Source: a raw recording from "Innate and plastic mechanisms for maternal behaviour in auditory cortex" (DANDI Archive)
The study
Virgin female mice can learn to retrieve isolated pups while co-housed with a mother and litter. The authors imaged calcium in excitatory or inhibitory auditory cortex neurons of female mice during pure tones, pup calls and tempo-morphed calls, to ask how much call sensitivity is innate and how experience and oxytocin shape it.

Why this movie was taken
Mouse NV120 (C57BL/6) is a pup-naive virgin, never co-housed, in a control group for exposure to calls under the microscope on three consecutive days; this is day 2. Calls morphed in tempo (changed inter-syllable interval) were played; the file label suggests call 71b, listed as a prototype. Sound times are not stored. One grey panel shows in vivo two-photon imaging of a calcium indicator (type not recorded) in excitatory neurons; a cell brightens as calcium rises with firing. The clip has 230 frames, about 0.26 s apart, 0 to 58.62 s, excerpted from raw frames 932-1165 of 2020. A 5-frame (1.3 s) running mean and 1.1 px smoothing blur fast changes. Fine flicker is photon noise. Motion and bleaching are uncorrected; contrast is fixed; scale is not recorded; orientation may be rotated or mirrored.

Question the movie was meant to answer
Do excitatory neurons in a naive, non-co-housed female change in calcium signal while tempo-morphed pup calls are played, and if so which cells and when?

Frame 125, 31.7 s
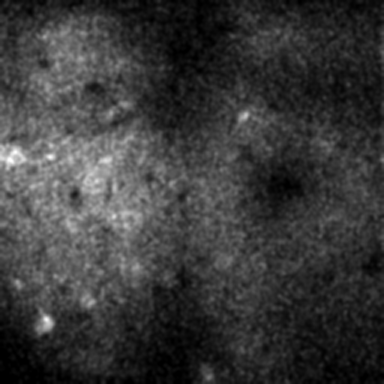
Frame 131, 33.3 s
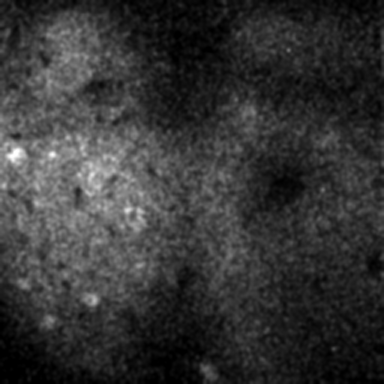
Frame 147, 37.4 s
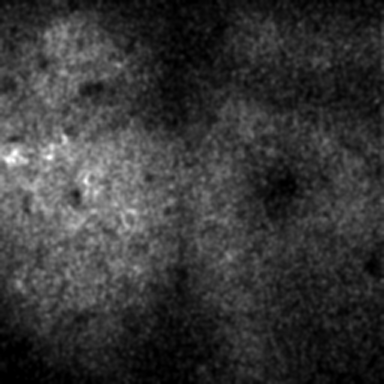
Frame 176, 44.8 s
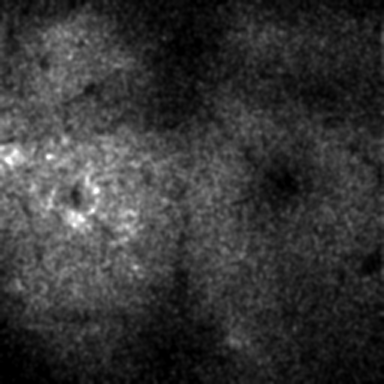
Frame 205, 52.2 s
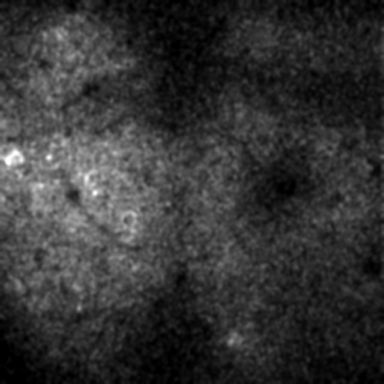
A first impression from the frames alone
Several processes around one vessel-like gap light up together and fade slowly, forming a partial halo. Near 44.8-45.1 s an irregular textured patch below the gap, a curved process on one side, a short streak on the other and the compact body at its edge are bright together, partly enclosing the dark gap. The patch also rose at 40.7-41.7 s, nearly vanished by 43.5 s, returned, then faded over several seconds, slower than the roughly 1-1.5 s decay of the wedge and rounded somata. The matching neuropil rise was local rather than patch-wide. If the gap is a vessel, possible sources are one neuron whose dendrites skirt it, several neighbouring neurons, or (speculatively) an astrocyte if expression is not strictly neuronal. The notes treat these parts separately, and their common arrangement is unexplained. The 44.8 and 45.1 s pictures share most raw frames, so they count as one observation.

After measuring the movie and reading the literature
Probably one nerve cell with two branches
Three of the four bright spots around a dark gap in a mouse's auditory cortex lit up together in all four strong events found across two recordings, most simply because they are one nerve cell and two of its branches, although the cell itself was not traced.

Cell identity could not be tested: no stack, marker, vessel dye or unaveraged frames exist here, and sound times are absent, so any response to pup calls is untestable. What follows concerns one site in one mouse on one day.

Near 41 and 45 s a textured patch beside a dark gap brightened with a curved process, a streak on the other side and a compact body. Three of the four behave as a unit. Across this movie and a second of the same field, patch, curve and streak rose together in all 4 strong patch events, and in 4 of 7 when weak ones are counted; a random small region is that bright in 7-13% of such windows. Their steepest rises agree within about one or two raw frames. A blind search for pixels rising in both main events put these three first.

The evidence is not all one way. Three weak patch events lacked joint partners, and curve and streak had small events of their own. A seed test that singled out the patch in the main movie (0.74 against 0.64 at most in 224 seeds) did not in the second, where 5 of 224 seeds did as well. In the main movie the whole-trace correlation of patch and curve only equals the largest of 150 random regions. Weak events lie near noise, and the streak borders a neighbour that fires alone, but that neighbour was silent in all four joint events.

The compact body is not shown to belong. It was bright around both main events, but rose about 0.8 s late in the first, correlates poorly with the rest in the window, and stayed near baseline in the second movie's two joint events.

The simplest reading is one neuron's soma and two dendritic stretches. Coupled soma and dendrite calcium, slower in the soma, is established (PMC6974354; PMC6664352); nothing here adds to it. The patch's half-decay, 1.3 and 2.8 s, lies within another soma's 1.0-6.7 s. The 1.3 s running mean blurs timing and could make events up to about a second apart look simultaneous in single frames; fixed contrast exaggerates the halo. Averaging cannot by itself create events at the same sites in a second recording. Distortion is unlikely: with the halo area left out, image similarity at all four joint events is ordinary.

The vessel link is unsupported: the parts lie 20-24 px from the gap's centre, do not trace its rim, and the curve leads away from it in the second movie. The source paper could not be opened. The use of this result is as a caution: dendritic pieces may be counted as extra cells.

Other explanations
1. Several neurons or processes that often fire together (about 14%). For: 3 of 7 patch events not joint; isolated curve and streak events; curve-streak r only 0.03 outside the events. Against: 4 of 4 strong events joint, and the neighbour by the streak silent in all four (z -0.7 to 0.7); patch-streak correlation survives removing that neighbour (partial r 0.64 main, 0.55 other).
2. Astrocyte or endfoot (about 2%). For: suggested halo, slow tail of the second event. Against: half-decay 0.5-1.5 s in the processes, onset within about one or two frames, excitatory labelling, processes 20-24 px from the gap centre. Astrocytes also show short microdomain events (PMC5524333), and the 1.3 s mean blurs kinetics, so it is not excluded.
3. Motion, focus or line distortion (about 2%). For: image similarity dips at 174-179 and at 191-195 of the other movie, and some static cells look streaked at 177. Against: with the halo area left out, similarity at the four joint events is ordinary (percentile rank 33, 49, 86, 14); in the main movie's worst tenth of frames patch z stays between -1.2 and 0.5. In the other movie that tenth includes 192-193, inside event 195.
4. Local neuropil (about 2%). Against: reference neuropil r with the patch -0.37 and -0.33 after global regression; the change is a blob with processes.

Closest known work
Nearest: PMC6974354 (opened). Awake mouse visual cortex: calcium transients in soma, trunk and tuft of one layer 5 neuron are highly coupled (peak-amplitude r 0.85-0.92 between compartments), slower in the soma; about 40% of somatic events attenuate toward the distal tuft. Same: joint events, slower soma. Differs: sparse labelling, traced cells, apical compartments, fast imaging. Nothing is left as new here except the place and animal.
PMC6664352 (opened): review; dendritic calcium as readout of backpropagating spikes, slower decay at the soma. Same mechanism; a review, with no cell like this one.
PMC5524333 (opened in part): astrocyte calcium lasting seconds or as short microdomains; bears on the rival only.
PMC5504123 (not opened, abstract): backpropagation calcium in layer 5 basal dendrites.
One search on neurons or dendrites around vessels found nothing matching.

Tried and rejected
Body as part of the unit: whole-movie r 0.55 favoured it; windowed r, later onset and absence in the other movie's two joint events did not. Motion as cause: not supported; the earlier view that the second event sits in a distorted stretch was narrowed, since the similarity dip disappears when the halo area is left out. Unusual slowness: partly upheld only. Day 1: inconclusive. The seed test of the lower-left soma gave 0.64, no better than the null maximum, so that test lacks a clear positive control. A check gave a picture but no numbers and was rerun as a check.

